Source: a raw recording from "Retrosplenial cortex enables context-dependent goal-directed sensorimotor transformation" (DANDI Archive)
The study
Thirsty head-fixed mice learn to lick for water within 1 s of a 3 ms single-whisker deflection, but only while one of two background noises plays (alternating every 20 trials); licking after a 10 ms tone is always rewarded. The authors ask how context changes the flow of cortical activity from sensation to movement.

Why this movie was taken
It is one of many sessions, not chosen for its content. Awake mouse RD055, left dorsal cortex through cleared skull, widefield; single cells unresolved. GCaMP6f in layer 2/3 excitatory neurons (line inferred): brighter means more population calcium, but blood volume also alters brightness (no haemodynamic correction). One dF/F panel minus each pixel's 25th percentile, -1.6% (black) to +5.7% (white); 15 raw frames averaged, 0.15 s per frame, 0-29.85 s; 27.8 µm pixels. Anterior right, lateral up, midline at bottom; top right corner is outside brain. Approximate positions (x, y %): whisker S1 (36,42), whisker S2 (34,26), auditory (26,18), tongue/jaw S1 (61,41), tongue/jaw M1 (74,52), anterolateral motor (80,66), whisker M1/M2 (70,81), retrosplenial (43,90). Brown noise, whisker unrewarded. Events: 2.9 s whisker, lick ~3.4, no water; 10.6 s tone, lick ~11.1, water; 17.6 s whisker, no lick; 25.2 s tone, lick ~26.0, water. Other movements unlisted.

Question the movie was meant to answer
Where and when does cortical brightness change around whisker and tone stimuli, with and without licking?

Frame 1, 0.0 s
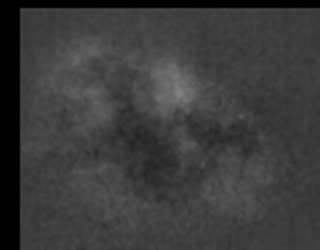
The excitatory neurons of layer 2/3 across this mouse's left dorsal cortex are the system here. Each GCaMP6f signal pools calcium from many cell bodies and their processes, so it reports population activity, slowed by the indicator and mixed with blood volume. From other work, a whisker deflection reaches whisker S1 and S2 through brainstem and thalamus within tens of milliseconds, then whisker motor cortex; a tone engages auditory cortex; and licking recruits tongue/jaw sensory and motor areas along with anterolateral motor cortex. The experiment asks how far whisker-evoked activity travels toward those licking areas when the background noise says a whisker lick will earn nothing, compared with an always-rewarded tone.

No listed stimulus has come yet, and the cortex is fairly quiet but not uniform. The clearest activity is a modest patch in lateral somatosensory cortex, between the whisker and tongue/jaw S1 sites, probably a face representation responding to small, unlisted orofacial movements, or else spontaneous activity. Weaker signal lies near auditory cortex, behind whisker S1 and near whisker motor cortex. Cortex medial to whisker S1, probably including limb and trunk areas, and tongue/jaw M1 sit near or below their own low reference, giving no sign of licking-related drive.

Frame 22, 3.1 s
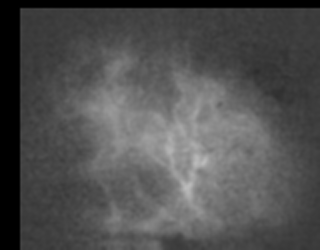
Frontal and orofacial cortex becomes active before the whisker moves, so the deflection cannot have started it. In the seconds before the stimulus, activity shifts between areas: a small focus lights up beside whisker S1 near 1.5 s, then cortex behind whisker S1 and medial somatosensory cortex rise at 2.1 s. By 2.7 s, tongue/jaw S1 and M1 and anterolateral motor cortex are bright together, and a band persists just behind whisker S1, while cortex in front of it is low. This probably reflects unlisted face or body movement, or rising arousal.

The whisker response appears at 3.0 s, in the first full step after the deflection: whisker S1 gains about 0.8% and S2 about 0.5%, with a rise running from the medial edge of whisker S1 toward whisker M1/M2. Vessels and midline edge are still unchanged then, so this onset fits thalamic input relayed through cortex rather than displacement. At 3.1 s, about 0.25 s before the lick, whisker S1 reaches 2.5%, but bright, branching vessels and a bright midline edge appear too abruptly for ordinary dilation; brain movement, perhaps from the mouse already moving to lick, inflates the now broad increase. The frontal signal may include lick preparation, but its early start prevents crediting it to the whisker.

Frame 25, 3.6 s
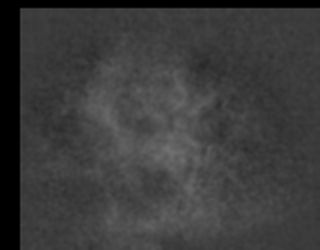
Cortical activity subsides around the unrewarded lick instead of building into a lasting frontal response. Whisker S1 and S2 are already dimmer by 3.3 s, consistent with a brief thalamic drive followed by inhibition and adaptation (known from other work). Tongue/jaw M1 and anterolateral motor cortex weaken by 3.5 s and lie near or below their low reference at 3.6 s. The lick at about 3.4 s therefore brings no visible new frontal rise. Its motor command may have been contained in the earlier frontal activity, and without water there is probably little consummatory licking to prolong it.

Modest signal remains behind whisker S1 and medial to tongue/jaw S1, perhaps in limb cortex, suggesting continuing sensory or movement-related input. The steep final drop is not purely neuronal: the vessels lose their brightness within one 0.15 s step, too fast for ordinary blood-volume change, so the brain probably moved back and exaggerated the fall.

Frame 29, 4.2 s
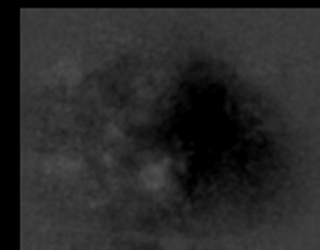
Tongue/jaw cortex now falls well below its own low reference after the unrewarded lick. The drop starts as a small focus between tongue/jaw S1 and M1 at 3.8 s, then deepens and spreads step by step through both areas and, less strongly, toward anterolateral motor cortex. By 4.2 s its centre reaches the display floor, so its true depth is hidden. The graded growth, without the earlier sharp vessel pattern, argues against another brain jolt.

Inhibition of licking circuits as the mouse stops licking without water could contribute, but when licking stopped is not listed. A delayed rise in blood volume, absorbing fluorescence about a second after these areas were active, would look similar, so suppression is not proven.

The change is regional: cortex in front of whisker S1 keeps a patch of signal until 3.9 s, then fades, while a focus medial to whisker S1, perhaps limb or trunk cortex, strengthens by 4.1 s and persists. Body movement probably drives it. Whisker S1 and S2 stay low, with no second response.

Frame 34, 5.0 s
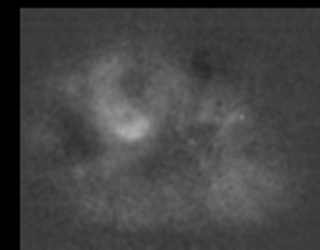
Whisker somatosensory cortex becomes active again with no listed stimulus, about 2 s after the deflection, too late for a direct sensory response. A weak ring around whisker S1 at 4.5 s grows by 4.7 s into an arc from behind whisker S2 through whisker S1, strongest at its medial edge at 5.0 s. Cortex near whisker M1/M2 brightens faintly from 4.7 s, and a patch between whisker S2 and tongue/jaw S1 joins at 4.8 s. This pairing suggests self-generated whisking or facial movement, with touch and movement feedback driving S1, though neither is listed.

Tongue/jaw cortex stays deeply low until 4.3 s, then recovers from its edges inward, leaving only a small lateral remnant by 5.0 s. Recovery within 0.7 s is fast for blood volume alone, so suppression ending or new activity probably contributes. The focus medial to whisker S1 fades by 4.5 s, while a diffuse medial band rises. Fine vessel-like detail near tongue/jaw M1 suggests slight brain movement too.

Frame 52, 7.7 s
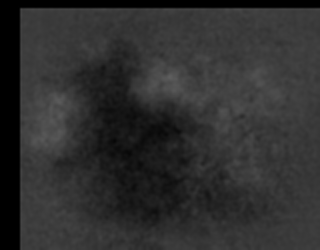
With no listed stimulus, the cortex cycles through several regional activity patterns, then somatosensory cortex falls broadly. The whisker S1 arc spreads into a weaker signal by 5.4 s, joined by a focus between whisker S1 and tongue/jaw S1. By 5.8 s activity is strongest around lateral tongue/jaw S1, with anterolateral motor cortex raised. Whisker S1 then fires a compact burst, rising from about 1% to 2.3% within one step at 6.0 s and fading by 6.3 s, probably from self-generated whisking. Cortex medial and anterior to whisker S1, probably limb cortex, takes over at 6.3 s and peaks at 6.9 s alongside frontal motor cortex and a patch behind whisker S1, while S2 and lateral whisker S1 dim. This shifting sequence suggests unlisted facial, whisker and limb movements, though spontaneous activity fits too; sharp vessels at 6.3-7.2 s point to some brain displacement. A spot and arc along the lateral frontal brain edge at 7.1-7.4 s stay bright while adjoining frontal cortex falls, so they more likely come from displacement or tissue outside cortex than from frontal neurons.

By 7.7 s signal is deeply low from S2 through whisker S1 to medial cortex, sparing a posterior patch and one beside tongue/jaw S1. Movement ending and local inhibition could silence these neurons, but delayed blood-volume rise over recently active cortex could also contribute.

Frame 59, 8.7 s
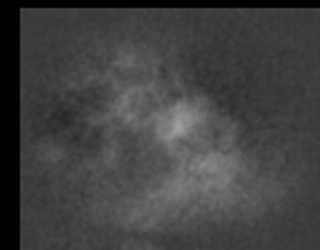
Somatosensory and motor cortex swing from a broad low into renewed activity, still with no listed stimulus and almost 2 s before the tone. The low first deepens: by 8.0 s it covers whisker S1 and medial cortex and reaches anterolateral motor cortex, sparing a small focus between whisker S1 and tongue/jaw S1. Much of it lifts by 8.1 s, too abruptly for blood volume alone, so synaptic drive returning to these neurons probably contributes.

Tongue/jaw S1 leads the recovery, and by 8.4 s activity extends from a strong focus behind it toward tongue/jaw M1. It dips at 8.6 s, then returns by 8.7 s with a band along medial cortex, probably limb areas, and moderate signal around whisker S1 and S2. Cortex behind whisker S1 stays low. This face-then-body order suggests unlisted orofacial movement followed by limb movement, though spontaneous activity could look similar. Sharp vessel detail at 8.4-8.6 s suggests slight brain displacement, making the size of these swings uncertain.

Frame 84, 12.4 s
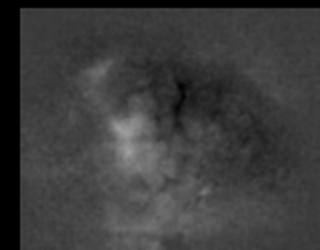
Orofacial and frontal cortex activates in the run-up to the rewarded lick and is already declining just after it. First, a focus between whisker and tongue/jaw S1 peaks at 8.9 s, then activity falls by 9.3 s, leaving faint posterior and medial patches at 9.9 s. At 10.2 s a band crosses from behind whisker S1 toward frontal cortex, and by 10.5 s lateral cortex from S2 to tongue/jaw S1 is raised, too early to credit to the tone.

At 10.8 s, about 0.2 s after the tone and 0.3 s before the lick, tongue/jaw S1 and M1, anterolateral and whisker motor cortex and medial cortex step up together, holding at about 1.5-3% through 11.1 s. Tone-driven lick preparation, arousal and movement could all contribute, but sharp vessels and a bright midline edge start in the same step, so brain movement inflates it. Auditory cortex shows no clear step, and whisker S1 falls from 1.5% to below reference by 11.3 s. Lateral orofacial signal fades first, leaving a medial, probably limb, focus at 11.4 s.

By 11.8 s most of it has collapsed, and tongue/jaw S1 is low, though far less deeply than after the first lick; dark vessels there suggest delayed dilation or displacement. At 12.4 s the medial edge of whisker S1 and adjoining medial cortex become strongly active, with a patch behind S2, probably driven by unlisted whisking or body movement.

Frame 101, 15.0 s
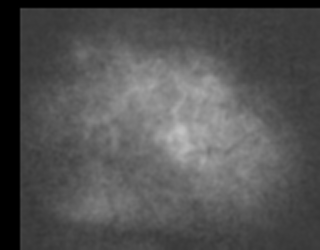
Layer 2/3 activity leaves somatosensory cortex and re-emerges in lateral face and frontal areas, with no listed stimulus and 2-4 s after the water reward. The whisker S1 patch fades by 12.9 s as a focus farther medial and forward, probably limb cortex, strengthens. By 13.3 s whisker S1 and medial cortex are deeply low, reaching the display floor just in front of that focus. Delayed dilation could deepen the low where activity preceded it by about a second, but the fast onset also suggests lost drive or inhibition.

From 13.5 s cortex in front of whisker S1 recovers, and tongue/jaw S1 and M1 rise to about 1% by 14.1 s, probably reflecting orofacial movement such as late licking or swallowing. A spot and arc along the lateral frontal edge also brighten from 13.2 s, but they repeat the fixed pattern of 7.1-7.4 s and begin while nearby cortex is still low, so displacement or tissue outside cortex is likelier there. By 14.6 s the rise spans auditory to frontal cortex, suggesting movement with arousal. At 15.0 s it peaks medial to tongue/jaw S1, with a weaker posterior-medial patch. The formerly dark vessel now appears bright, so displacement or falling blood volume probably inflates this rise.

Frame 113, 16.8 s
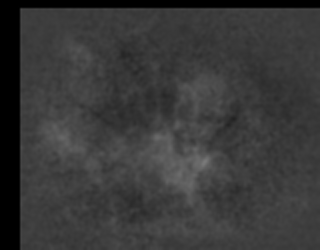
Layer 2/3 activity moves from lateral face cortex into medial somatosensory and frontal cortex, then collapses, still with no listed stimulus. By 15.3 s the lateral rise weakens while posterior and medial cortex catch up. By 15.9 s two regions dominate: cortex behind whisker S1, and a larger area from probable limb cortex into frontal motor cortex. These join by 16.5 s as a band from the medial edge of whisker S1 forward, as retrosplenial cortex dims. This face-then-body sequence resembles the one near 8.7 s, probably reflecting limb or postural movement, though spontaneous activity fits too.

By 16.8 s only a weak limb-area patch and a posterior focus remain. Lateral cortex dims 1-2 s after its peak, and dark vessels appear near tongue/jaw cortex from 16.2 s, so delayed dilation probably contributes, perhaps with displacement. The final medial drop, within 0.3 s, suggests lost drive as well. Whisker S1 and S2 are now low, 0.8 s before the next deflection.

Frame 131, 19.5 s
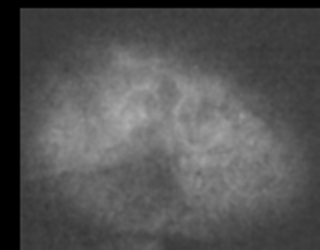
The whisker deflection at 17.6 s evokes a brief, local whisker response and no lick, then most of dorsal cortex activates together more than a second later. Before it, limb-area activity persists at 17.2 s, and by 17.6 s whisker S1 and frontal motor cortex are low. At 17.7 s, in the first full step after the deflection, whisker S1 jumps by about 1%, centred on its mapped site, and S2 by about 0.5%, while tongue/jaw S1 barely changes. This fits thalamic drive. The step is about as large as the one after the first, licked deflection, but starts from a low level and has faded by 18.0 s instead of growing. Similar steps occur without stimuli, so one trial cannot prove it is evoked. Tongue/jaw M1 and anterolateral motor cortex stay near their low reference through 17.9 s, unlike before the first deflection, then rise modestly, to about 1.0% and 0.6% at 18.3 s, with no lick listed; this could be unlisted face movement or an aborted lick.

A lateral face band grows between S2 and tongue/jaw S1 and persists to 18.6 s, while medial cortex is low, perhaps partly from delayed dilation after its earlier activity. By 19.1 s whisker S1, S2, posterior and frontal cortex rise together, strongest in whisker S1 at 19.5 s. That is too late for direct touch; unlisted whisking with arousal is likelier. A lateral vessel brightens too, so slight displacement may inflate the rise.

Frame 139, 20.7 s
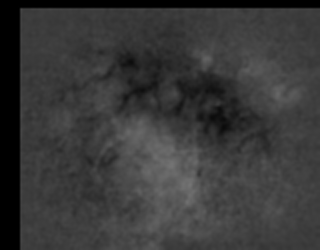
The broad activation sweeps from whisker and tongue/jaw cortex into medial cortex, then ends, with lateral orofacial cortex falling first and deepest. At 19.6 s layer 2/3 signal is strongest along the medial-front edge of whisker S1 and around tongue/jaw M1. By 20.0 s probable limb cortex has joined, while cortex between S2 and tongue/jaw S1 is already dimming. As that low expands, an arc along the posterior and medial edges of whisker S1 stays strong to 20.4 s, probably because whisker or body movement still drives it. This order again suggests face-then-body movement, unlisted here.

The collapse is staggered: tongue/jaw S1 falls from about 2.3% to its reference between 20.1 and 20.6 s, whereas whisker S1 holds 2.5% until 20.4 s and then loses it within 0.3 s, suggesting that excitatory drive or arousal drops. By 20.7 s a low runs from S2 through tongue/jaw S1, while limb cortex keeps a modest patch. Dark branching vessels there, about a second after the peak, fit delayed dilation; bright spots along the lateral brain edge suggest displacement too. Neuronal silence is therefore not proven.

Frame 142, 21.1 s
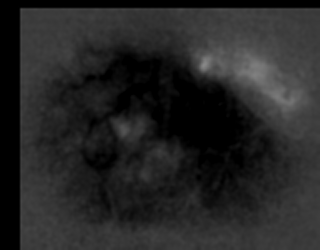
Dorsal cortex now enters a widespread low, with no listed stimulus and about 1.5 s after the broad activation peaked. The low deepens first from S2 through tongue/jaw S1. By 21.0 s it has extended through anterolateral motor cortex, and by 21.1 s tongue/jaw S1 and M1 reach the display floor, hiding its true depth. Whisker motor and posterior cortex fall less, and cortex nearest the midline changes little.

Two somatosensory sites hold out: the medial edge of whisker S1 and probable limb cortex. Limb cortex briefly sharpens at 20.9 s before fading, so local sensory or movement-related drive probably outlasts the wider drop.

The step-by-step deepening, its timing and the dark vessels fit delayed dilation over recently active cortex. Falling arousal or local inhibition could add to it, but the sum cannot be separated here. A strip along the lateral frontal brain edge brightens in parallel, more likely from displacement or tissue outside cortex than from local neuronal activity.

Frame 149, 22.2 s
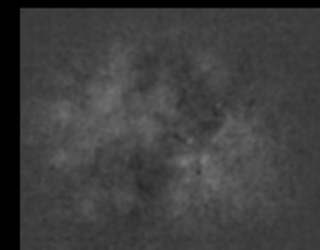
The widespread low first completes itself, then lifts, again with no listed stimulus. By 21.5 s the two holdouts, the medial edge of whisker S1 and probable limb cortex, are lost, and much of central cortex sits at the display floor. Posterior cortex begins to recover at 21.6 s. By 21.9 s whisker S2 and cortex behind whisker S1 lead, followed by posterior-medial cortex at 22.1 s. By 22.2 s modest signal spans S2 and whisker S1, and another zone runs from behind tongue/jaw M1 toward anterolateral motor cortex.

Limb cortex was active late, lost signal late and remains low longest, which supports delayed dilation as one cause. Dark vessels still cross lateral cortex at 21.9 s. Yet the widespread rise within about 0.3 s seems fast for blood volume alone, so returning excitatory drive or arousal probably adds to it. The bright lateral frontal edge fades at the same time, suggesting that reversing displacement also contributes. The modest frontal signal is therefore not evidence of a lick command.

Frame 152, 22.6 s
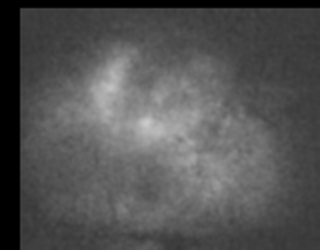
The whisker sensory network becomes strongly active again with no listed stimulus, 5 s after the last deflection and 2.6 s before the tone. S2 and cortex along the posterior edge of whisker S1 lead at 22.4 s. By 22.5 s a focus at the medial-front edge of whisker S1 and another between tongue/jaw M1 and whisker M1/M2 have joined. At 22.6 s the two sensory sites are brightest, while the motor focus levels off and tongue/jaw S1 fills in. Self-generated whisking, with touch and movement feedback, probably drives this, perhaps with rising arousal, though spontaneous activity could look similar.

The medial edge of whisker S1 was also a late holdout, yet it now leads over limb cortex, which stays relatively low. Clearing blood alone therefore explains the pattern poorly, and renewed excitatory drive is likely. The dark vessels do fade, so falling blood volume or displacement may enlarge the broader rise. Anterolateral motor cortex rises only moderately, giving no clear sign of lick preparation.

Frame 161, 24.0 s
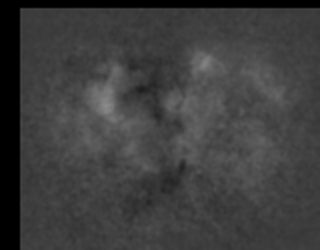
Whisker-area activity spreads into nearly all of dorsal cortex, then collapses, with no listed stimulus and more than a second before the tone. At 22.8 s the posterior whisker S1/S2 band blurs into a broad rise, which the bright, sharp vessels show is inflated by brain displacement. By 23.1 s two foci dominate: the medial edge of whisker S1 and probable forelimb cortex medial to tongue/jaw S1. The forelimb focus is largely gone by 23.4 s, while the whisker edge and a medial wedge persist. This again resembles whisking followed by limb movement, probably with arousal, though neither is listed.

Activity weakens through 23.6 s, and most is lost between 23.7 and 24.0 s, suggesting excitatory drive ends. Dark patches in front of whisker S1 and in medial cortex, about a second after the peak, fit delayed dilation too. Against this fall, cortex at the posterior-lateral edge of whisker S1, toward S2, becomes active again at 24.0 s, doubling whisker S1 signal to 1.3% and suggesting renewed whisker-related drive. A small spot lateral to tongue/jaw S1 also stays bright; it belongs to the edge pattern seen at 20.7-21.6 s, so it is weak evidence for orofacial activity. Anterolateral motor cortex is only faintly raised.

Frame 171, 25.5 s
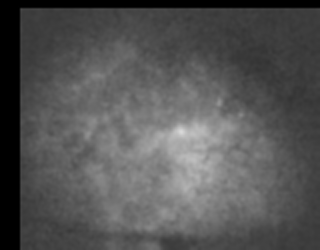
Face and frontal motor areas become active before the tone, then nearly all of dorsal cortex joins them after it. Medial somatosensory cortex first drops to the display floor at 24.3 s, about 1.2 s after its peak. Its dark vessels fit delayed dilation, though so fast a fall suggests lost drive or displacement too. Meanwhile, by 24.8 s activity spans tongue/jaw S1 and M1 and anterolateral motor cortex, at about 1-2%. That is 0.4 s too early to be tone-evoked; unlisted orofacial movement is likelier. A bright spot and arc along the lateral brain edge accompany it, but probably arise from displacement or tissue outside cortex.

The frontal signal holds through 25.2 s. Whisker S1, S2 and then probable limb cortex start to rise in the first two steps after the tone, by 25.4 s, before the midline edge sharpens, so this onset is not just displacement. By 25.5 s, about 0.3 s after the tone and before the lick, the rise is broad, strongest in probable forelimb cortex and toward whisker motor cortex. Sound-driven arousal, movement and lick preparation could all contribute, but auditory cortex is only modestly raised and lick areas do not stand out. The sharp midline edge now shows that displacement inflates this rise.

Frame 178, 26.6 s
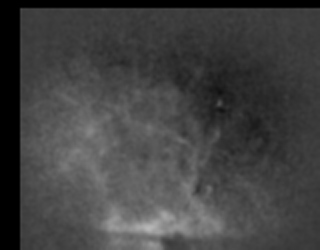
Probable forelimb cortex is the strongest site in the run-up to this rewarded lick, while the licking areas rise more weakly alongside it. Its layer 2/3 signal builds to about 4.6% medial to and behind tongue/jaw S1 at 25.8 s, about 0.6 s after the tone. Tongue/jaw S1 and M1 reach 2.6% and 2.3% at 25.7 s and anterolateral motor cortex 1.7%, much as before the first tone lick. Forelimb or postural movement accompanying the lick probably drives the focus, and lick preparation may contribute to the frontal rise. The compact focus disperses by 26.1 s and medial signal fades through 26.6 s.

Around and after the lick at about 26.0 s, tongue/jaw S1 and anterolateral motor cortex fall step by step, leaving a lateral-frontal low by 26.6 s. As with the first tone lick, the orofacial rise precedes the lick and declines once licking starts, so neither trial shows a sustained response to water. Delayed dilation after the frontal activity from 24.8 s could contribute to the low, alongside lost drive.

A focus behind whisker S1 outlasts the forelimb peak, then fades. Paired bright and dark vessel edges and the sharp midline strip indicate brain displacement from before the lick onward, so the strip is weak evidence for retrosplenial activity.

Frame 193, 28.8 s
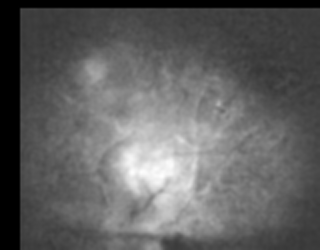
Layer 2/3 activity moves from whisker cortex into a strong medial somatosensory focus, with no listed stimulus and almost 3 s after the rewarded lick. First, tongue/jaw S1 stays low through 27.3 s, deepest just lateral to its mapped site, while tongue/jaw M1 is already near its reference. Lows followed the first two licks as well, watered or not, so they do not mark reward, but this one and that after the first rewarded lick are smaller and shallower than the one after the unrewarded lick. An equally deep low at 21.1 s came with no listed lick. Delayed dilation and lost drive remain possible causes.

By 27.6 s a diagonal band runs from behind S2 past whisker S1 into probable limb/trunk cortex. Whisker S1 and S2 strengthen at 28.1 s, then a ring medial to whisker S1 at 28.5 s fills into an intense patch by 28.8 s. Whisking followed by limb or trunk movement probably drives this, though neither is listed. A separate focus between auditory cortex and S2 is too late to be tone-evoked.

Frontal areas recover only moderately. Bright vessel edges and a bright midline edge at 28.8 s suggest displacement inflates the broad rise, but the compact patch was building before that and is probably largely neuronal.

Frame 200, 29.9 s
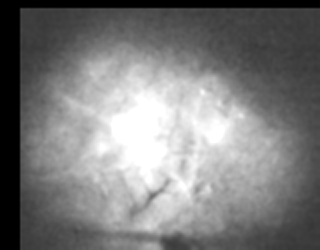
Layer 2/3 activity shifts from limb/trunk cortex back to whisker and orofacial cortex, ending in the recording's strongest broad rise, over 4 s after the tone and with no listed stimulus. The medial patch expands forward and reaches the display ceiling at 28.9 s, when sharp vessels show that displacement inflates it. By 29.1 s activity bridges the medial edge of whisker S1 and cortex behind tongue/jaw S1, then separates into whisker-edge, limb and tongue/jaw foci by 29.4 s.

The tongue/jaw focus strengthens at 29.6 s. The whisker edge surges at 29.7 s as limb signal dips, then activity spreads across much of whisker S1 by 29.9 s at the display ceiling, hiding its true peak. Renewed whisking and facial movement, with arousal, probably recruit these neurons, though spontaneous activity fits too. In that last step every area climbs together, limb cortex included, as the midline edge brightens again, so displacement adds to it; dark medial vessels suggest dilation or displacement as well. Anterolateral motor cortex reaches its own highest level, about 3.4%, but as part of this global rise, so it is no clear sign of a lick command. Such large unlisted events make single-trial stimulus responses hard to isolate.

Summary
Layer 2/3 excitatory neurons across dorsal cortex combine touch, sound, movement and arousal. GCaMP6f pools their calcium, mixed here with blood volume and brain displacement. In this mouse, activity never settled into a quiet baseline. Regional patterns replaced one another within about a second, mostly without listed stimuli.

After the first deflection (2.9 s), whisker S1 and S2 rose from 3.0 s, but frontal cortex was already active at 2.7 s. The unrewarded lick was followed by a deep tongue/jaw low (4.2 s). The second deflection (17.6 s, no lick) brought a brief, local rise of about 1% in whisker S1. Orofacial and frontal cortex rose before both tone licks (10.8-11.1 and 25.5-25.8 s) to similar levels, with probable forelimb cortex strongest before the second.

The largest events were unlisted: broad activation at 19.5 s, paired whisker-area foci at 22.6 s, and medial cortex (28.9 s) and whisker S1 (29.9 s) reaching the display ceiling. Self-generated whisking, limb movement and arousal probably drove them. Several events ended in broad lows, as at 7.7 and 21.1 s, where lost drive and delayed dilation cannot be separated.

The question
Partly. Both deflections were followed, in the first full step, by a similar whisker S1/S2 rise (3.0 and 17.7 s). With a lick, it added to frontal activity that had begun beforehand and grew until 3.1 s; without one, it faded by 18.0 s, and tongue/jaw M1 and anterolateral motor cortex stayed near reference through 17.9 s, then rose modestly. Rises this size also occur without stimuli. In a related delayed-lick task, the early whisker response appeared with a calcium indicator but not with tdTomato [PMC8285666]. Clear auditory responses to the tones were not seen, although one was visible in this mouse in another session. Before all three licks, by 0.25-0.5 s, sharp vessels or a bright midline edge appeared, so displacement inflates the lick-related rises. There was one deflection per outcome, both tone trials had licks, and only the unrewarded context was shown. Large unlisted events therefore prevent attributing these differences to licking or context.

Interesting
1. Activity several times passed from face or whisker cortex to probable limb/trunk cortex (8.4-8.7, 15.0-16.5, 19.5-20.3, 28.1-28.8 s), but also the other way (12.9-14.4, 28.9-29.9 s), and over the whole recording face and limb signals were most alike at almost no delay. A fixed order is therefore not supported; movement bouts and spontaneous waves both fit. Face, whisker and paw video, aligned to many bouts and compared with still periods, would separate them.

2. Tongue/jaw lows followed both rewarded and unrewarded licks, deep and wide after the unrewarded one (4.2 s) but small and shallow after the rewarded ones (11.8-12.8, 26.6-27.2 s); an equally deep low came without a listed lick (21.1 s). They could combine lost drive, inhibition and delayed dilation. In a GFP mouse from the same study, dark branching vessels and medial lows beyond -3% occurred without any calcium signal, so blood alone can reach this depth, although its fastest changes were several times slower than the fastest here. I am confident the lows are not specific to reward, but unsure of the mechanism. Haemodynamic correction with 405 nm excitation or reflectance imaging, plus layer 2/3 electrophysiology, would test this.

3. The medial edge of whisker S1 repeatedly acted as a focus: it outlasted a broad fall (20.3-21.1 s), was active early in recovery (22.6 s) and surged at 29.7-29.9 s. It might represent particular whiskers or integrate whisker and body signals. Recurrence is moderately certain, identity a guess. Mapping single whiskers and body parts, with motion-corrected two-photon imaging, could identify it.

